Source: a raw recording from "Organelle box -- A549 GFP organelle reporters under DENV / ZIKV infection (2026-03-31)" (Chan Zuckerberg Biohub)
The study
Live A549 human lung adenocarcinoma cells, each well carrying one GFP-tagged organelle marker, were imaged in 3D every 6 h on a spinning-disk confocal in two uninfected wells, a Dengue virus well and a Zika virus well. Six markers were used in the collection.

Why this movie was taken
It is one of nine fields with this marker from the Zika virus well (D6), part of a systematic survey and not chosen for what it shows. Fields of one well may overlap and are not independent replicates. Left panel: GFP-tagged RAB11A, a marker for recycling endosomes, as a maximum projection that may not span the full cell depth (gamma 0.7; the brightest parts can saturate). Right panel: label-free phase of the same field, one plane. Scale 0.352 µm per pixel. There are only 4 frames, at 0, 6, 12 and 18 h after the first frame; filming began a few hours after virus was added, exact delay and dose not given. No channel reports which cells are infected. Cells can move, divide or detach unseen between frames. Display contrast is fixed; bleaching, drift and focus are not corrected.

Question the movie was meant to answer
Do the distribution and brightness of the RAB11A signal, and the shape and number of the cells, change over 18 h in a Zika-virus-infected well, and if so how?

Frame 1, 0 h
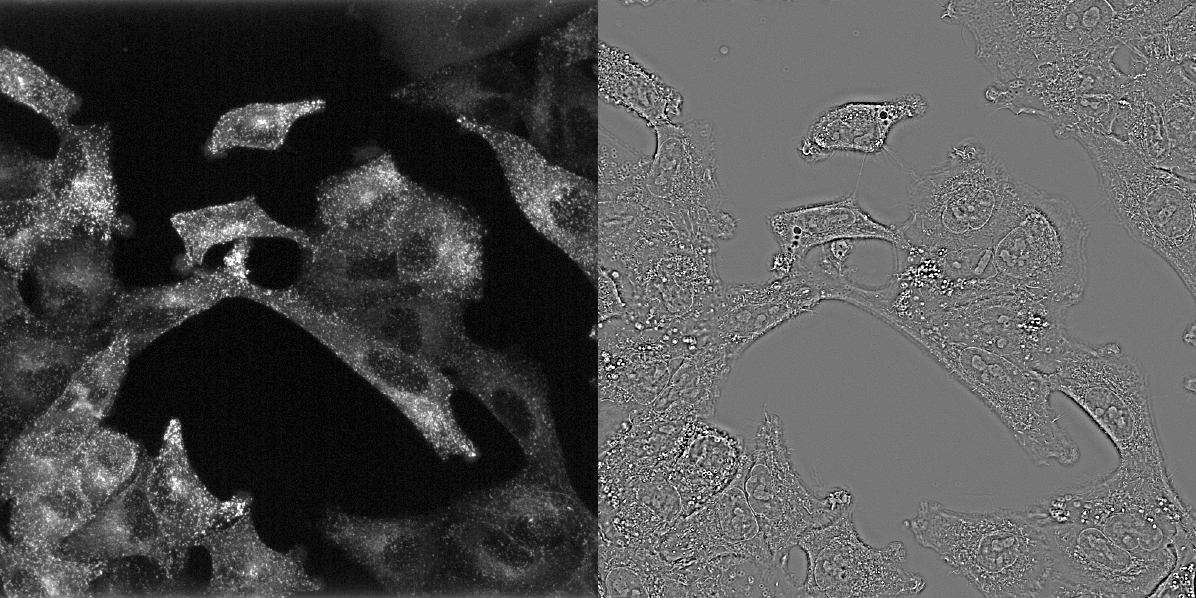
These A549 lung epithelial cells are sorting internalised membrane proteins through RAB11A-positive recycling endosomes. RAB11A is a small GTPase that, when GTP-bound, recruits effectors linking these carriers to motors. In other cells, the carriers gather near the centrosome and move along microtubules and actin to return receptors and integrins to the surface, supporting adhesion and migration. Zika virus replicates on remodelled ER and leaves through the secretory pathway, so the experiment asks whether infection eventually disturbs this neighbouring traffic or the cells themselves.

For now the recycling system looks dispersed and intact. Fine RAB11A puncta fill the cytoplasm around dark nuclei, and several cells, both the isolated one and some in the islands, also hold a brighter juxtanuclear cluster that is probably the pericentrosomal recycling compartment. Puncta crowd into several tips and free margins, consistent with delivery to protrusions, although local thickness also raises a projected signal. Brightness differs greatly between neighbours, probably largely from uneven marker expression; it cannot identify infected cells.

Most cells are flat and attached, in islands around open gaps that take up about a third of the field, with thin strands linking the isolated cell to its neighbours. Some hold dense granules or vacuole-like bodies, but widespread rounding is absent. Since virus was added hours earlier, this is an early baseline rather than an uninfected state.

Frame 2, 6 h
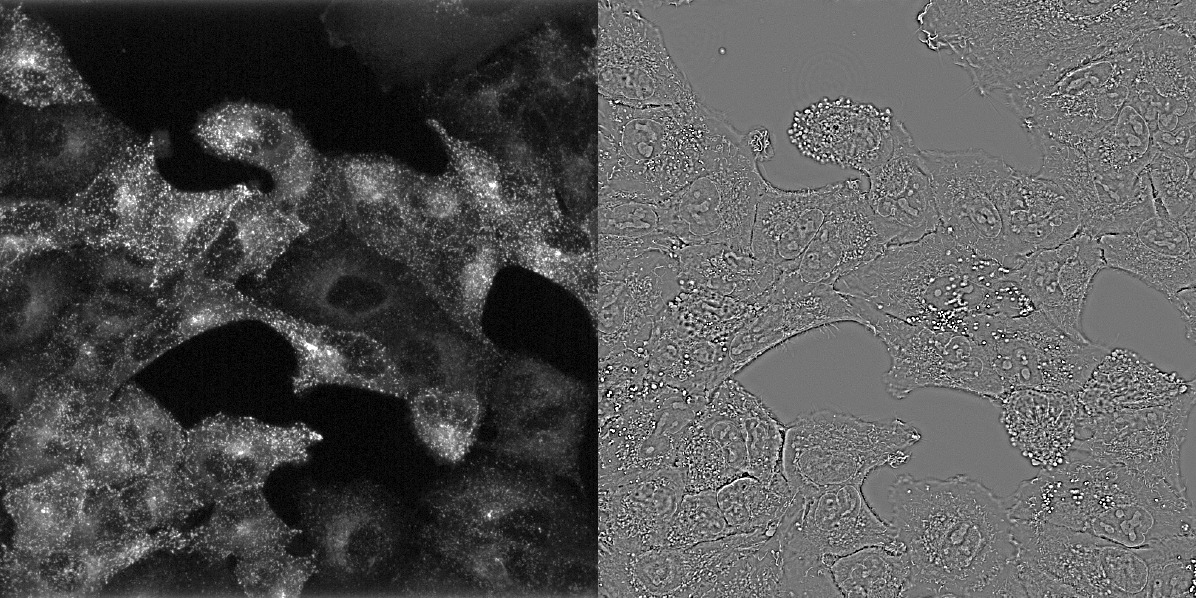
The epithelial cells are spreading and migrating into the open spaces, so the islands have joined into a more continuous sheet: open area falls from about a third of the field to about a sixth, and the central gap has shrunk. The nuclei that can be counted by eye rise from roughly 30 to just over 40, probably too many for division alone in 6 h, so cells entering the field must add to spreading and unseen divisions. The smooth, concave edge of the remaining gap suggests a margin under tension, probably from actomyosin.

Recycling endosomes remain abundant and dispersed through this rearrangement. Compact juxtanuclear RAB11A clusters are about as common as at 0 h, so the probable pericentrosomal compartment is kept rather than newly formed, and puncta still crowd one protrusion tip at the gap. Dim neighbours persist, so there is no uniform rise or loss of signal.

Three cells at free margins have become compact and granular, their edges studded with refractile beads about 2 µm across, probably small surface blebs or rounded protrusions. Two of them keep bright punctate RAB11A and the third is dim. They could be stressed, infected or partly retracted; nothing here separates these. Most cells stay flat and attached, so widespread cytopathic damage is not evident.

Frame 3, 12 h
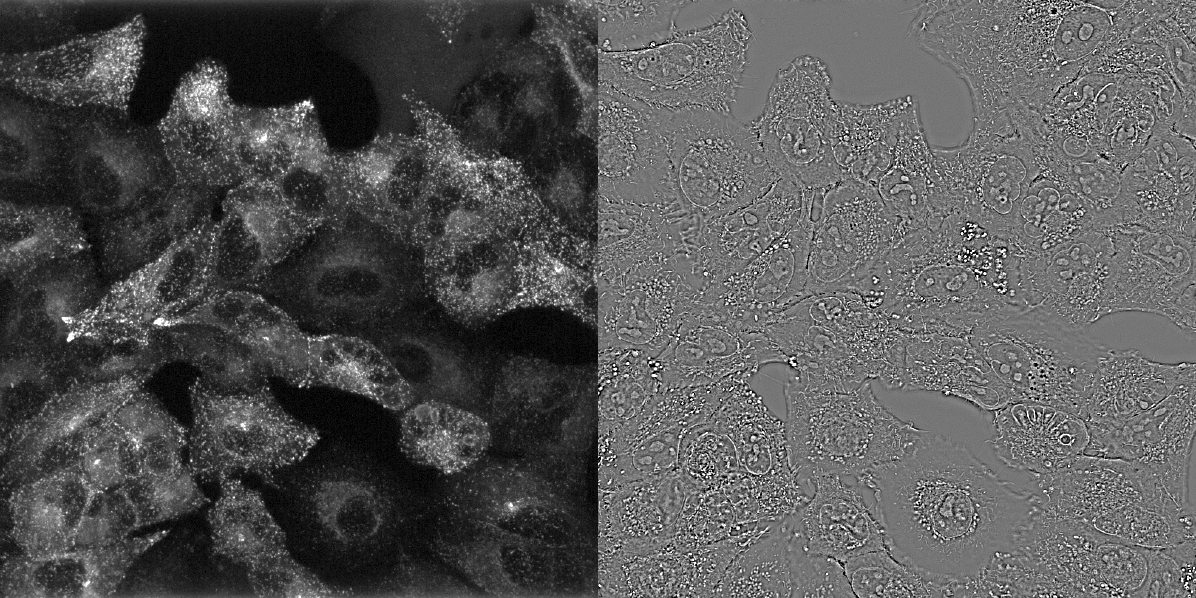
The epithelial cells keep spreading and crawling into open space, closing the sheet further: only about 6% of the field is still open, the central gap is now a small hole and a narrow slit, and a very flat, weakly RAB11A-positive cell covers much of the lower opening. This takes working adhesion and actin, so most cells still seem healthy, whether infected or not.

Where the curled, beaded cell sat at the upper margin, flatter cells with clear nuclei now advance, and the beaded cell by the right-hand gap also seems to have flattened. If these are the same cells, their compact state was reversible, which weakens the reading of them as dying. The third compact cell, by the slit, persists: it has lost its rim of beads, but clear radial ridges or elongated vacuoles now stand out inside it, with RAB11A puncta around dark spaces. Zika can cause vacuolation in other cells, but nothing here identifies infection.

Recycling endosomes stay punctate, with juxtanuclear clusters in several cells. Intense RAB11A now packs two tapered tips of elongated cells, perhaps carriers concentrating in extending or retracting processes. Neighbours do not share this, so no sheet-wide redistribution is evident.

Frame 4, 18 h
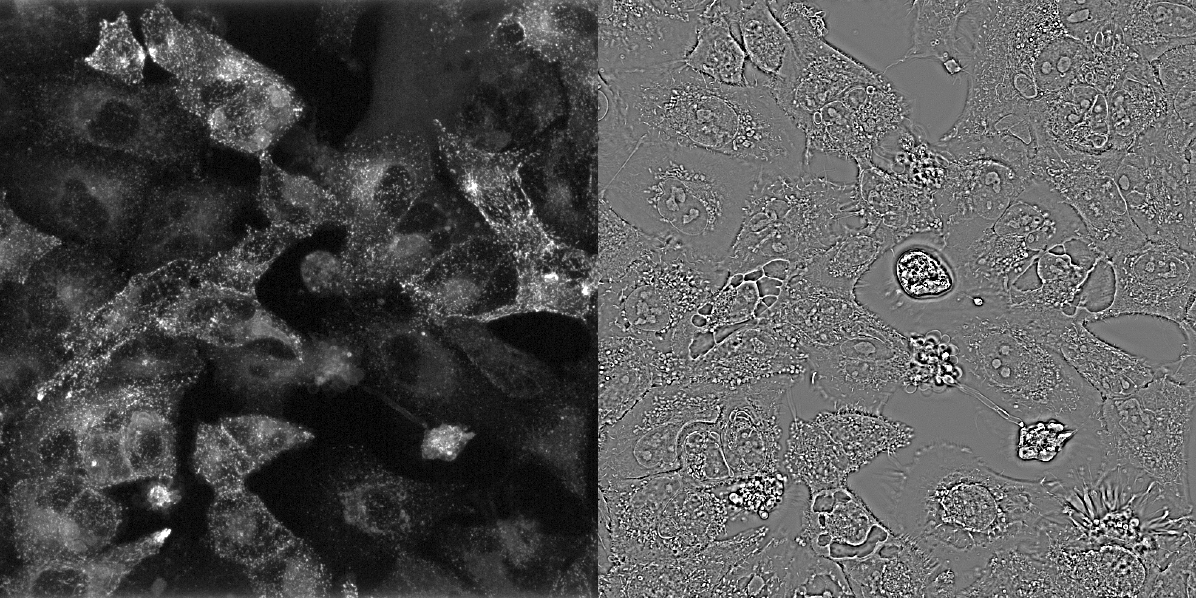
Several epithelial cells have now collapsed, and the sheet stops closing: the upper opening still narrows, but new spaces open where cells have shrunk. A rounded cell about 20 µm across sits in a new central gap where a flat, weakly RAB11A-positive cell lay at 12 h, probably that same cell detaching, although mitotic rounding is possible. Elsewhere, cells have become clusters of blebs, suggesting apoptosis-like contraction, and one lower cell is fringed with probable retraction fibres. The compact cell by the slit has probably shrunk into the knobbly, tethered body there, and its bright elongated neighbour is gone, with the bleb cluster at the tether's other end probably its remains. Large clear compartments, some over 10 µm long, now ring the nuclei of several attached cells.

RAB11A stays punctate in most spread cells, so recycling endosomes have not dispersed across the sheet, but in elongated cells at the upper right puncta give way to streaks and edge lines. Several collapsed cells show hazier signal, perhaps from disrupted endosomes or simply greater thickness. Mean signal in covered areas drops by about 4 to 12%, depending on how cells are outlined, partly because bright cells have shrunk.

Three uninfected fields keep closing to 18 h with only isolated blebbing or rounded cells, so this collapse exceeds that background. In other work A549 cells given Zika virus began rounding about a day after infection (PMC9431523), and Zika causes ER-derived vacuoles (PMC6971992). A late cytopathic effect is therefore plausible, but no marker shows which cells are infected.

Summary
A549 cells sort internalised membrane proteins through RAB11A-positive recycling endosomes, which in other cells return receptors and integrins to the surface and so support spreading and migration. At 0 h the cells formed islands around open gaps, with RAB11A puncta dispersed through the cytoplasm, crowded at some tips and, in several cells, gathered in a juxtanuclear cluster, probably the pericentrosomal recycling compartment. By 6 h the islands had joined, while three cells at free margins had become compact and beaded. By 12 h the central gap was nearly closed and two of those three seemed to have flattened, so adhesion and motility were still working in most cells. Between 12 and 18 h several cells collapsed: one rounded up, others became blebbed clusters, one was fringed with probable retraction fibres, and large clear compartments appeared around the nuclei of attached cells. Most remaining cells stayed spread and kept punctate RAB11A. Three uninfected fields showed only isolated blebbing or rounded cells, so Zika injury is plausible, but the movie does not show its cause.

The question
Partly. Cell shape changes clearly: cells spread and merge from 0 to 12 h, then a minority round, bleb or retract at 18 h. Open area falls from about 33% to 16% to 6% of the field, then stops falling as new spaces offset further closure. Visible nuclei rise from roughly 30 at 0 h to about 45 at 12 h by eye, through entry as well as possible division, so births and deaths cannot be counted. RAB11A distribution shifts only locally: juxtanuclear clusters persist throughout, two tips become very dense at 12 h, streaks and edge lines appear at 18 h, and signal is hazier in several collapsed cells. Mean RAB11A signal in covered areas falls by about 16 to 21% over 18 h, against changes of +8 to -11% in three uninfected fields and -2 to -15% in two other Zika fields. That modest dimming is steepest here but overlaps between wells, and flattening, expression differences and which cells occupy the field could explain it. Two other fields of the same Zika well also hold rounded, blebbing or vacuolated cells at 18 h, but they are not independent, and the uninfected fields opened were mostly sparser at the start. A549 cells elsewhere round from about 24 h after a high Zika dose (PMC9431523), yet wild-type A549 cells kept their confluency for six days after a low dose (PMC7349056). Without the dose, replicate wells or an infection marker, no change can be assigned to Zika.

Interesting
First, between 12 and 18 h RAB11A in elongated cells at the upper right changes from fine puncta to streaks and lines along the borders. Recycling carriers may be becoming tubular, or docking at contacts or retracting edges, though thin margins could simply outline them. An uninfected field also shows fine RAB11A filaments at 18 h, so the pattern is not specific to the Zika well. Confidence is moderate for the pattern and low for the cause. Staining E-cadherin and integrin, with faster live imaging, would test it.

Second, large clear compartments accompany the late collapse. They ring nuclei, mostly inside single cell outlines, and RAB11A is dark over the largest, which favours swollen vacuoles; Zika makes ER-derived vacuoles in other cells (PMC6971992). Elsewhere puncta overlie them, so spaces opened by retracting neighbours remain possible. Similar compartments appear in two other Zika fields at 18 h but were not evident in three uninfected ones. Confidence that they are vacuoles is low to moderate. Fluid-phase dextran, a membrane dye, an ER marker and viral envelope staining would separate these.

Third, collapse seems to involve both weak and bright RAB11A cells: the rounded cell probably came from a weak one, the tethered body and the bleb cluster joined to it from two brighter ones. Marker overexpression is then unlikely to be the only cause. Confidence is low, because identities were inferred across 6 h gaps. Minute-scale tracking with caspase and infection reporters would test it.

